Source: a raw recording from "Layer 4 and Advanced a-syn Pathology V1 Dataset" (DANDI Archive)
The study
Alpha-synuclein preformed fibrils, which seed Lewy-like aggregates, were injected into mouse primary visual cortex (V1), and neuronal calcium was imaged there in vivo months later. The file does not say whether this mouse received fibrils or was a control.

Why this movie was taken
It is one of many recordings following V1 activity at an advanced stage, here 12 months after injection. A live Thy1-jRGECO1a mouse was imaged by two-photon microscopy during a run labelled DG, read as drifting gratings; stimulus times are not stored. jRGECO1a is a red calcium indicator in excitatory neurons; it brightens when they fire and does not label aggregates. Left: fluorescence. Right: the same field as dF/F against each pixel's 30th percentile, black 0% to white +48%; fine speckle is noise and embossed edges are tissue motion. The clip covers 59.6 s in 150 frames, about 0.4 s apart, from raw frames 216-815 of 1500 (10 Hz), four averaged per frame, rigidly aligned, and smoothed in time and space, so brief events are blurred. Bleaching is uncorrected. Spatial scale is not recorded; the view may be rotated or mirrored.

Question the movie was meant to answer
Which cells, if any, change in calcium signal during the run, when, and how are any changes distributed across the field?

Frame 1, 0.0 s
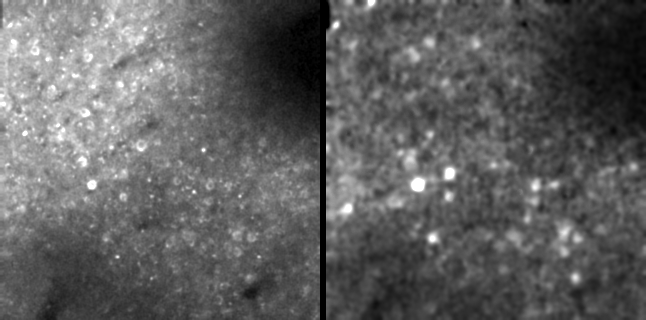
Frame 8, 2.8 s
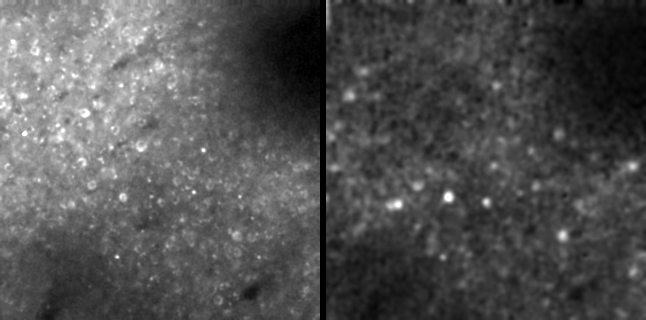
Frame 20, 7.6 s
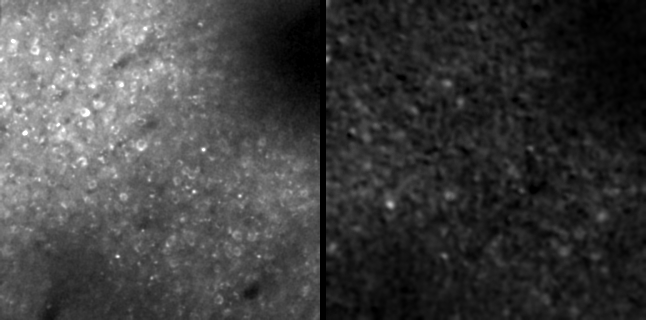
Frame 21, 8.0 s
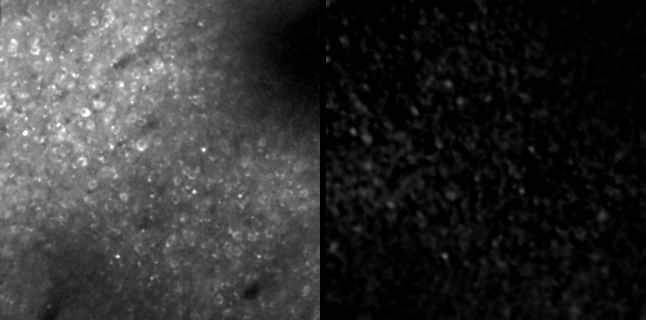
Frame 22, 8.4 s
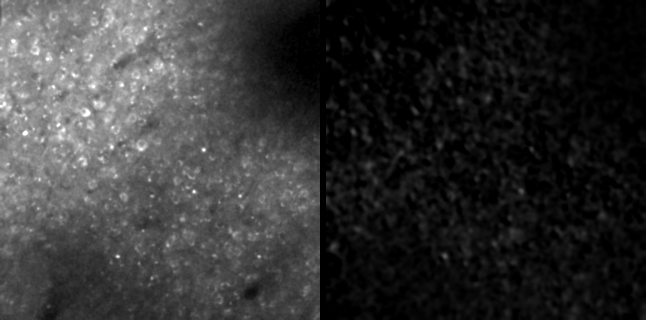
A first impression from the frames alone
The same neuronal group returns after 43 s over a much lower neuropil signal. Seen: the brightest soma, its compact neighbour, the nearby cell of 2.8 s and several distant somata reappear at 44.0 s in nearly the same pattern as 0.0-1.6 s. The notes count about twenty of 35 participants as shared, four times chance. Neuropil was about 20% above baseline the first time but only 4-6% the second, while the strongest somata again reached the top of the scale. Inference: a stable ensemble may be recruited by selective or recurrent drive that does not depend on general excitation. Slow bleaching or baseline drift could exaggerate the neuropil difference.

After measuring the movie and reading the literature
A scattered group of neurons fires twice
In one recording, a scattered group of visual-cortex neurons lights up twice about 43 seconds apart, both times while the brain image is shifted the same way, but the supposed drop in background signal is mostly slow fading and the cause of the return is untested.

What speaks against a strong claim comes first. The neuropil contrast is largely drift; the movement link rests on two episodes; and a test of it in the same mouse's other grating run failed. Behaviour and stimulus records, which would settle the cause, are not stored.

The return itself is real in this movie. Of 456 somata chosen from structure alone, 41 take part in frames 1-7 and 36 in frames 108-114; 14 are shared where 3.2 are expected. Among 208 activity-detected somata, 32 are shared against 20.2 expected. Matching cells for their activity elsewhere leaves a smaller excess in overlap (p=0.0095), while the population-vector match of 0.63 remains well outside shuffles (p=5e-5). It is not carried by a few bright cells. The order of firing is not preserved, and a looser circular-shift test did not support the return. None of five other movies shows a comparable return, though one could not be tested.

Neuropil around the participants stood 23% above baseline in event 1, but 16-19% above in nearby frames outside it. Relative to neighbours the two rises are about 7% and 9-11%. Event 1 has no earlier frames, so its size depends on the drift model.

Both events coincide with the movie's two top-edge displacements, frames 1-9 and 107-113. Activity follows that edge with r=0.84, but with both events removed r is -0.38. The edge was chosen after inspection. Movement or arousal is therefore a likely (about 0.5) but inferred cause. In the same mouse's other grating run, three such shifts recruited no clearly shared group.

Axial motion is not excluded. Large changes are mostly gains, peaks are staggered, and 5 of 26 shared cells fire without the shift. Yet small losses are also commoner than in controls, and changes outside participants correlate. A repeated grating is also open: a rhythm near 4 s marks four of five grating runs and not the spontaneous run, but event 2 crosses a trial boundary and other windows at that lag do not match.

Averaging and smoothing cannot link moments 43 s apart, but hide onset; the excerpt supplies only two events.

No source paper was found. Recurring V1 ensembles and movement-linked V1 cells are well described; nothing here bears on alpha-synuclein, since the injection is unknown.

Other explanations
1. Axial motion bringing the same cells into focus, about 0.15. For: same shift direction in 2 of 2 events; 21 of 26 shared cells not seen above z 5 elsewhere; event difference images correlate outside cells (0.28; controls 0.08, 0.00) and in 410 non-participants (0.22; control 0.07); at the 0.1 contrast level losses nearly match or exceed gains (19 gains/11 losses, 16/14, 17/23 of 456; controls 2-5 losses). Against: above 0.15, gains 12-13, losses 2-5; skew 2.3-3.8, controls -0.5 to 0; no z<-4 among 208 cells; staggered peaks; 5 of 26 firing without the shift. In 10 crops most somata brighten in place, but several are barely visible at rest and one is weak in event 2. No z-stack, so it cannot be excluded.
2. The same grating shown again, about 0.15. A neuropil rhythm near 40 raw frames (4 s; best periods 39.5-40.5) appears in 4 of 5 grating runs, not in the spontaneous run; 43-44 s is near 11 trials. Against: event 2 crosses a trial boundary; other windows 110 frames apart correlate only up to 0.23. Stimulus identity not stored.
3. Spontaneous recurrent ensemble, about 0.15; the reader's form, independent of general excitation, about 0.05: its neuropil evidence is mostly drift.
4. Fibril pathology: not testable, injection unknown.

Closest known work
Nearest: PMC8376248 (opened): V1 ensembles recur within sessions and over weeks, with unchanged correlation to locomotion. Same: a scattered V1 group returns. Differs: healthy mice, many activations, running measured. Left as new: only that a two-event return occurs in a 12-month recording of a mouse of unknown injection.
PMC9512619 (opened): fidgets recruit up to 47% of visual-cortex excitatory neurons during passive viewing; motion artefact argued against from prolonged, delayed timing. Differs: behaviour filmed.
PMC5030095 (opened): 47% of V1 layer 2/3 excitatory cells locomotion-responsive under visual stimulation, 28% in darkness. Differs: no test of repeat identity.
PMC5289925 (opened): most V1 neurons keep a stable degree of locomotion modulation over 14 days.
PMC8643497 (opened): raised whisking-linked activity and correlation in S1 of fibril-seeded mice. Differs: S1, striatal seeding, known controls.
PMC7318612 (abstract only, a check, not opened): axial motion artefacts.

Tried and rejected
Sequence replay: order not preserved. Precise 44 s repeat: population similarity peaks broadly at 106 frames (42.4 s), per-cell at 113. Duplicated frames: 25 cells join only event 2 and 20 only event 1. Saturation: 0.1% of pixels. Residual in-plane shift: at most 0.2 px. Could processing make it? Averaging four frames and 1-2-1 smoothing cannot link frames 100 apart, but hide onset and order. The fixed 30th-percentile baseline with fading made most of the neuropil contrast. The excerpt (600 of 1500 frames) cuts event 1 and limits the sample to two. Registration could not create the ring somata but leaves the edge rows used here. Edge link in other movies: top edge, lag 2, r=0.51 (rec_16238618), 0.58 (rec_16238553), 0.28 (spontaneous), weak in two; two lags and four edges were tried, uncorrected. In rec_16238553 one shift at frames 143-144 had no activity.

